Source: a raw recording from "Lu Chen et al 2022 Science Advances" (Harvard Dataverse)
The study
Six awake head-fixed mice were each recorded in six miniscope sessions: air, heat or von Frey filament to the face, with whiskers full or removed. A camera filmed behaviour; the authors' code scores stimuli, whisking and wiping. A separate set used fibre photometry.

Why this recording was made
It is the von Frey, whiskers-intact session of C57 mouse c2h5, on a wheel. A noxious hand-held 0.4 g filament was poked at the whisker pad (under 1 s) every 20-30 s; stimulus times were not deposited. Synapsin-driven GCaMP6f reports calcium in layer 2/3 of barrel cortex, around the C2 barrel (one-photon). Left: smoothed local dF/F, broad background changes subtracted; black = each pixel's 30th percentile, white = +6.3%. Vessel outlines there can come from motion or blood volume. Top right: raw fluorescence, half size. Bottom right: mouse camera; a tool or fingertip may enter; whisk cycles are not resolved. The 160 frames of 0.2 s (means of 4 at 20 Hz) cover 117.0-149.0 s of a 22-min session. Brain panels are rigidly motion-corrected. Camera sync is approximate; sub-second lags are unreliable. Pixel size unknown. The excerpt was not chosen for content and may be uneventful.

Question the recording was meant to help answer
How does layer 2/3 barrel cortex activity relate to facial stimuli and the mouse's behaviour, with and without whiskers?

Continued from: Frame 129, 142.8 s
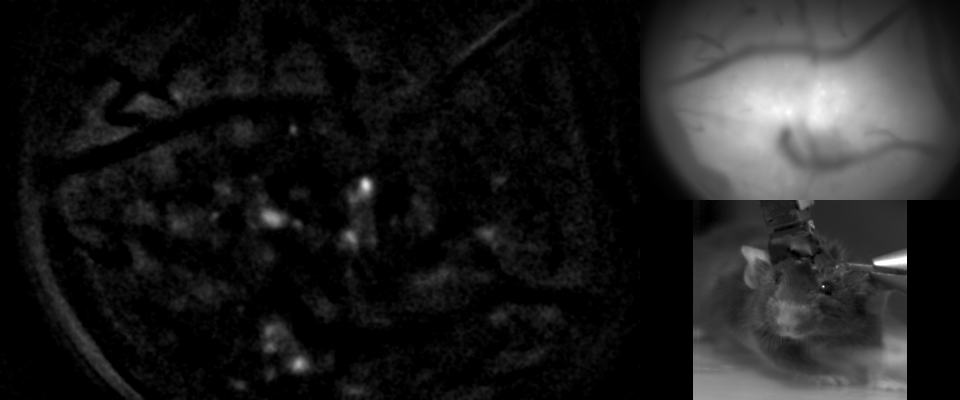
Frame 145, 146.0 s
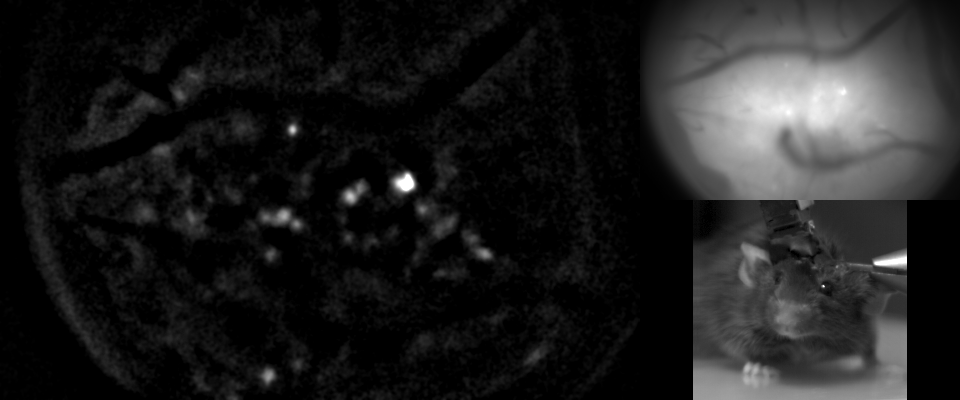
Layer 2/3 hands activity on twice more, two to four seconds after the poke, as the mouse goes from vigorous movement to slower, smaller steps or a pause. Two neurons, one of them the later recruit near the large vessel, are strong at 143.4 s and fade by 145.0 s, probably as calcium is cleared. A cell to one side of them reaches the display ceiling at 144.4 s, then declines. The drop-shaped neuron, weak at 145.0 s, flares by 145.4 s. By 146.0 s the spot is larger because the cell touching it, moderately bright at 117.0 s, has joined. Both stand out in raw fluorescence, and their offset in time shows that adjacent neurons fire separately. The neuron that was strongest at 117.0 s also fires, peaking near 145.8 s. A neuron farther out peaks at 145.4 s and dims, more like a brief burst. The group near the isolated cell gradually quietens.

The forepaws blur through 144.4 s, but one looks planted from 145.0 s. With no filament or wipe evident, the last bursts fit slowing, whisking or arousal better than touch.

The large vessel darkens along its whole length by 143.8–144.4 s, and its outline weakens by 146.0 s. This slower course suggests a blood-volume rise, though motion may contribute.

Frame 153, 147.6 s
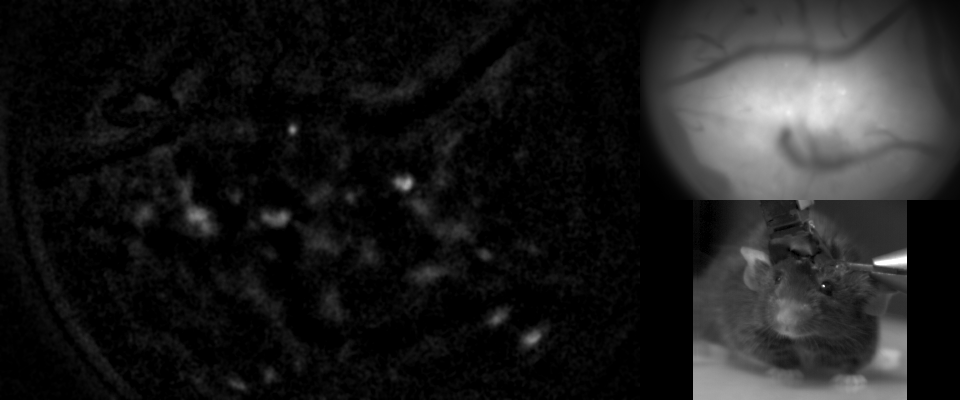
Layer 2/3 lets its last strong bursts die away while a few peripheral neurons join, as the mouse resumes stepping after only a brief pause. The drop-shaped neuron and the cell touching it stay at the display ceiling to about 146.2 s, then dim through 147.6 s. This fits calcium clearance in both, perhaps slowed by a few residual spikes. The neighbouring pair fades too. The small cell hugging the large vessel peaks at 146.0–146.2 s, its strongest flare in the excerpt and well away from any contact, then declines.

Between 146.2 and 146.6 s two spots near the edge of the field brighten together, and a group on the opposite side strengthens. The pair then declines gradually while that group holds, which suggests a short burst in the former and continued firing in the latter. One of the edge spots lit up at the same place at 124.6 s, and both did near 128.7 s. That recurrence and slow decay favour neurons over brain motion. The forepaws change position over the same frames, with no filament or wipe evident, so stepping, whisking or arousal could drive both.

By 147.4–147.6 s the large vessel's dark outline breaks up and the outer rim changes, making the new diffuse patches near the main cluster doubtful as spiking.

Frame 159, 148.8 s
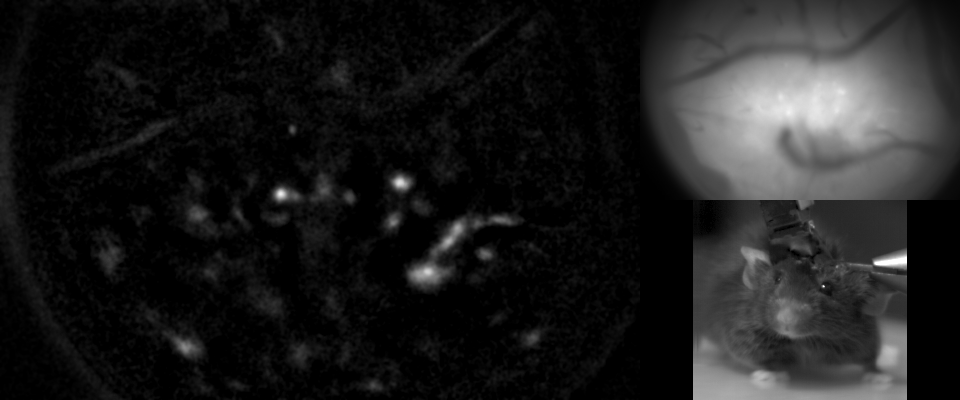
Layer 2/3 starts another round of selective firing while the mouse keeps stepping, about seven seconds after the second poke. In the main cluster, one neuron emerges around 148.0–148.2 s and stays strong from 148.4 s, while the crescent-shaped cell beside it fades in place. Because both are visible together, the newcomer is probably a separate neuron, not its neighbour displaced by brain motion. A second cell rises by 148.6 s, below the drop-shaped neuron. The drop-shaped neuron itself has dimmed, and at 148.8 s the cell touching it brightens abruptly. The bright spot moves by about one soma width from one to the other while other cells hold their positions, so a second neuron firing explains it better than renewed spikes in the first or brain motion.

The forepaws change position, with no filament or wipe evident, so locomotor, whisking or arousal-related input is the likelier drive.

Beside the curved vessel, a patch lengthens into a branching band while the large vessel's outline turns bright, as stepping becomes weaker than in the earlier run. A vascular change or brain motion explains the band better than spiking, though neurons may lie beneath its brightest end.

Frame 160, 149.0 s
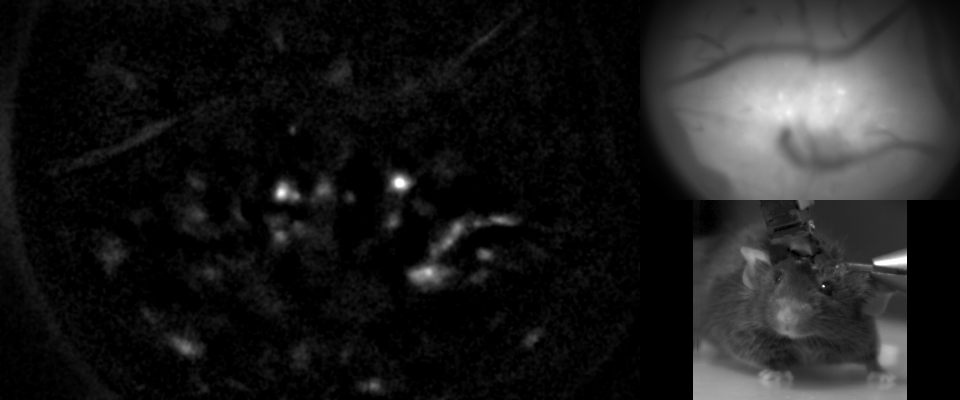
Layer 2/3 ends the excerpt still firing selectively. The cell touching the drop-shaped neuron brightens again and now reaches the display ceiling, at the place where it was moderately active at 117.0 s. The drop-shaped neuron stays dim beside it. A rise sustained over successive frames in one of two adjacent cells makes renewed spiking in that cell likelier than brain motion or a shared background change.

The recent recruit on the other side of the cluster stays strong and its signal broadens, perhaps because an adjoining cell has joined. Below it, the crescent-shaped cell has almost faded while a weak compact spot appears beyond it, where one of the adjacent pair lies; one frame cannot show whether it is starting a new burst.

The nearer forepaw blurs less and looks set down, with no filament or wipe evident, so stepping, whisking or arousal remains the likelier drive than touch. The branching band beside the curved vessel persists, slightly weaker, still probably vascular or motion-related.

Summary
Touch and noxious signals from the whisker pad reach layer 2/3 of barrel cortex through brainstem, thalamus and layer 4, where they join movement and arousal signals. GCaMP6f reports the resulting spiking as slow calcium transients. Throughout, small, changing groups of neurons fired, mostly in bursts that faded over one to a few seconds; many apparent plateaus were display saturation.

Sparse firing at rest (117.0 s) gave way to joint recruitment as whisking and movement began and the filament approached (120.0–121.0 s). The tip reached the pad near 121.6 s and the filament bent at 122.4 s, as the eye narrowed. A broad surge peaked at 122.8 s, and neurons kept joining while the mouse ran. Running stopped near 129.7 s; new bursts still occurred at 131.5 s and, jointly in at least three cells, at 135.5 s. Movement resumed near 137.7 s. A second poke (bending at 141.6–141.8 s) again brought eye narrowing, a broad surge (142.2 s), vigorous movement and staggered recruitment. Selective firing continued to 149.0 s.

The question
The movie answers this partly. Both pokes were followed by a brief brightening of the whole field, strongest on one side. Running onset without a filament (138.3–139.1 s) brightened mainly the opposite flank, so poke-related and movement-related input probably differ in place. Single cells are less clear: several that led around the first poke fired again at 128.5 s without one. Recruitment at 138.5 s, before the filament, supports a link to movement, as reported for layer 2/3 during running with whisking [PMC6565743]; recruitment at 120.4–121.0 s does not, because the filament was already near. Firing at 131.5 and 135.5 s shows that running is not required. Touch, pain and the reaction overlap in time, and no wipe was visible. Two pokes, loose sync and unresolved whisking prevent a firm conclusion. In this mouse's whiskers-trimmed excerpt broad rises also followed the pokes, without the same one-sided pattern, but whisker dependence needs whole sessions.

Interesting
1. The far side of the field rose as the filament reached the pad (121.6 s) and peaked just after each poke, about a fifth above its displayed resting level; the opposite flank rose at movement onset and again after the pokes. Local dF/F hides this. It could be separate touch and movement zones. Confidence is moderate: two pokes, and blood or focus changes may contribute. Pokes aligned over the session, with barrel mapping and a calcium-independent channel, would test it.

2. An isolated cell fired only around the two pokes (from 121.4 and 141.4 s), while adjacent neurons elsewhere fired at different times, as at 119.4, 146.0 and 149.0 s. Touch-selective cells may sit among cells with other preferences. Recurrence is convincing; selectivity is a guess. Whole-session tracking with shuffled controls, and two-photon imaging, would test it.

3. The joint burst at 135.1–135.9 s came with planted paws, still whiskers and no poke. It could reflect internal drive. Spiking is likely; its cause is unknown. Pupil tracking, high-speed whisker video and thalamic silencing could distinguish these.

The large vessel darkened over a few seconds of running and recovered as movement weakened or stopped, including near 148.8 s. Locomotion dilates cortical arteries in other work [PMC7556878], so blood volume is likely, though focus shifts may contribute.

